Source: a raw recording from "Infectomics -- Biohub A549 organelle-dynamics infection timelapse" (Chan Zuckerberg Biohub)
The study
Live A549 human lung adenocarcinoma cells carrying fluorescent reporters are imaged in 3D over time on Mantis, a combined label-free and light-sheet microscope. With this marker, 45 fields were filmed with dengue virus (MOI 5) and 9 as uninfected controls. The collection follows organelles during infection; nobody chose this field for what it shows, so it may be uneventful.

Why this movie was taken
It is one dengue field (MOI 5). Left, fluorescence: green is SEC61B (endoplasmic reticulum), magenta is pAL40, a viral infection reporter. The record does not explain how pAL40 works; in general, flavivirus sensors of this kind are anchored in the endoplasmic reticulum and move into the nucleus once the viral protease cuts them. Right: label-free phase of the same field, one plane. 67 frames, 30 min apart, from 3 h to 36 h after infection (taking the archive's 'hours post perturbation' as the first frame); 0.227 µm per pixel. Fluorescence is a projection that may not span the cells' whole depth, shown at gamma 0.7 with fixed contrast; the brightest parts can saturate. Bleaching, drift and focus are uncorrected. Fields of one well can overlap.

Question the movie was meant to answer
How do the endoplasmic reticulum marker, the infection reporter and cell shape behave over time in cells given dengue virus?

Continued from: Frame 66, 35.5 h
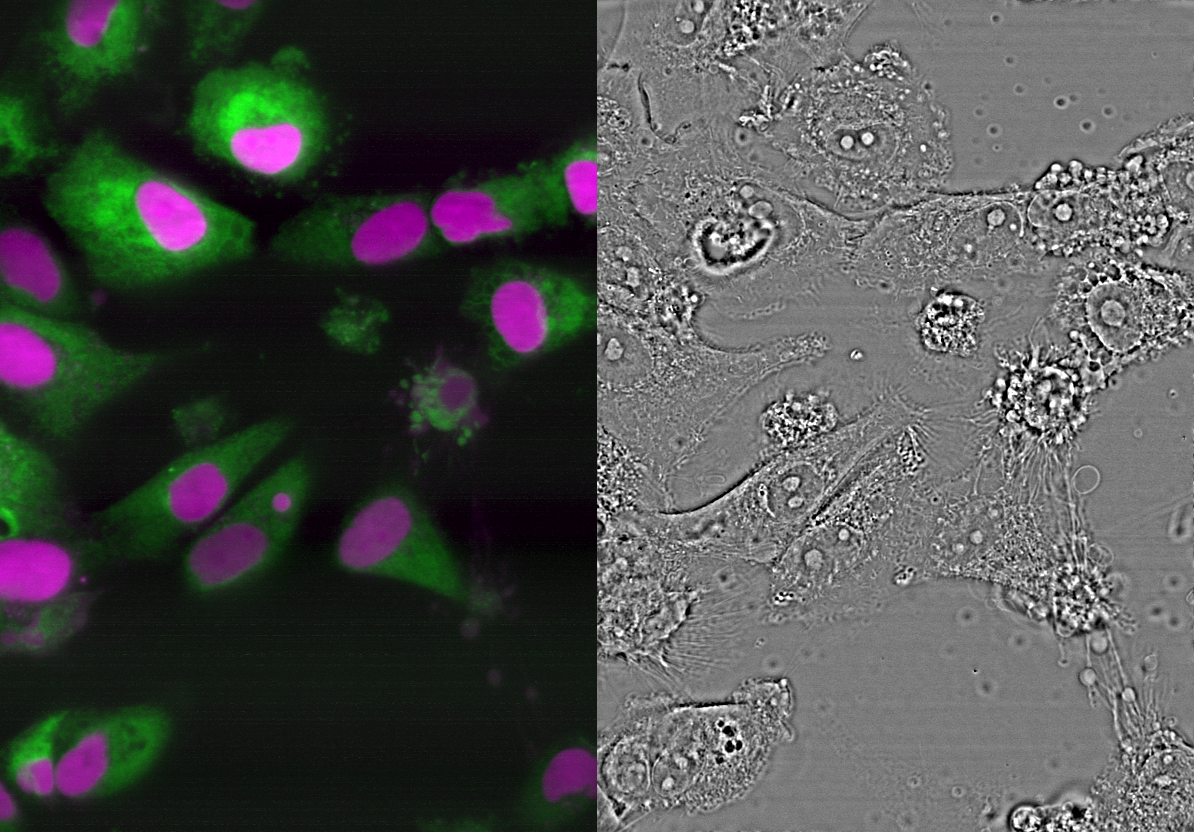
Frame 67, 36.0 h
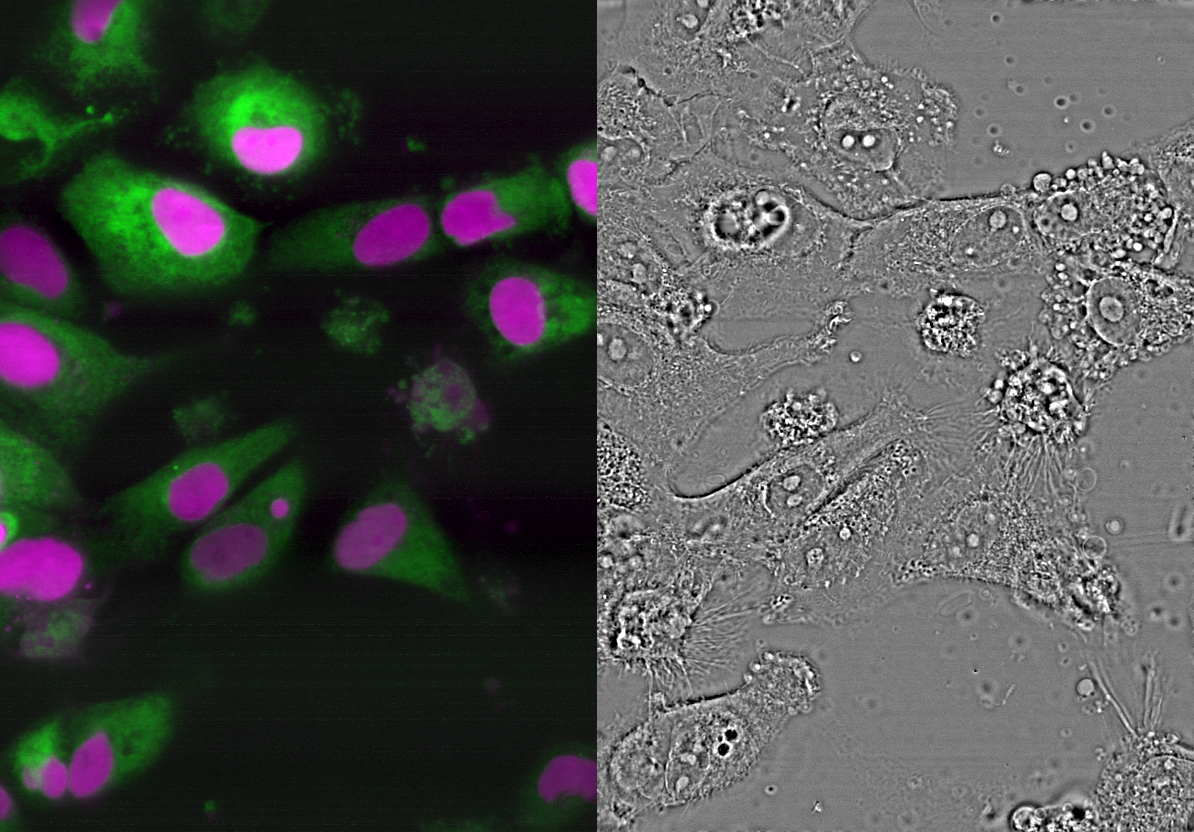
The movie ends with corpses still breaking down beside cells that keep their nuclei sealed. The compact right-hand corpse's pAL40 body has faded to a faint remnant by 36 h while its SEC61B fragments persist, again as expected if soluble reporter leaks out before ER membrane disappears. The lobed-nucleus cell near the left edge is now a contracted bleb cluster trailing retraction fibres, which confirms the death suspected at 35.5 h. Many of the strands toward the lower-right cell have gone, probably snapping or retracting as attachment fails.

Survivors keep nuclear pAL40, and the upper SEC61B-rich cell still has dense ER in its nuclear dent. At the upper-left edge, a SEC61B-positive cell without visible nuclear pAL40 extends a thin ER-containing process.

Over the movie, reporter relocation came first, then local ER and nuclear remodelling, then scattered death. Three uninfected fields kept pAL40 out of nuclei to 36 h, dividing and without comparable collapse, so relocation and death can be credited to infection. Dense ER beside an indented nucleus is only more frequent here, not unique, because uninfected cells show milder versions.

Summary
Dengue uses the ER to make and replicate its genome, and its protease probably frees pAL40 from that membrane to enter nuclei. At 3 h pAL40 was mostly cytoplasmic, with nuclei largely dark. Nuclear signal rose from about 5 h and filled most reporter-positive nuclei by about 14 h. Dividing cells released it and their daughters recaptured it, often within 30 minutes, so import was probably fast and reporter release limiting in undivided cells.

From about 16–17.5 h, SEC61B gathered in dense patches beside dented or lobed nuclei, often reversibly and often soon after mitosis. Mitosis was last seen clearly around 21 h. The first cell to die spilled nuclear pAL40 at 21 h, had recaptured most of it by 21.5 h and collapsed by 22 h; its sister followed by 24.5 h. More cells collapsed into blebs from 26.5 h, especially at 31.5–32.5 h, including cells with smooth nuclei. Some cells vacuolated and recovered, at least temporarily. Corpses lost pAL40 before SEC61B. At 36 h, survivors still kept nuclear pAL40.

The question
The movie, read with uninfected fields, answers most of this. The sequence is clear: pAL40 relocates (3 h versus 14 h), the ER and nuclei remodel locally (16–21 h), and cells bleb, collapse and detach (22–36 h). ER remodelling is patchy: SEC61B stays spread in living cells and breaks up only as they die. Cell shape stays largely normal until an abrupt collapse, although reversible blebs, vacuoles and retraction occur.

In three uninfected fields, none of about 700 nuclear measurements to 36 h showed more pAL40 in the nucleus than in the surrounding cytoplasm, whereas the typical nucleus here held about three times more by 13 h. Slow leakage is therefore an unlikely explanation, and a second dengue field behaved like this one. Uninfected cells also divided up to about 35 h without comparable collapse. Markedly lopsided ER around nuclei was commoner here (about two-thirds of measurements at 17–21.5 h, against about a quarter), but dented nuclei beside dense ER and beaded edges also occur without virus. The three control fields come from one well, and there is no independent viral marker or protease-resistant reporter. The absence of late mitoses here does not prove arrest, since the second dengue field still had mitotic-looking cells at 27.5 and 36 h.

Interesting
1. Nuclei bend around SEC61B patches, some with dim centres, then can round again. Several deformed soon after mitosis, including the two sisters that died first, and one branched nucleus apparently ruptured and resealed before its cell died. Replication membranes, centrosomal forces or faulty nuclear rebuilding could be responsible. I am confident of the association, not its cause. Zika's perinuclear ER compartments form without microtubules or actin [PMC10754076], so depolymerising microtubules would separate centrosomal pulling from viral membranes; double-stranded RNA, NS3, centrosome and lamin staining would help.

2. The left sister of the lower pair, born at 8–8.5 h, carries a small satellite body from 10 h to 36 h. It is consistently brighter in pAL40 than the main nucleus, nearly twofold up to 17.5 h. It is probably a micronucleus from that division that stays sealed and import-competent through infection; I am moderately sure. DNA, lamin and cGAS markers would test its identity and integrity.

3. Nucleoli look irregular or multiple in many cells at 3–14 h but often small and round by 36 h, whereas uninfected cells keep irregular or multiple nucleoli at 36 h. This could reflect reduced ribosomal RNA synthesis in infected cells. Confidence is low to moderate because phase shows one plane and I did not count them. Fibrillarin staining and nascent-RNA labelling would test it.

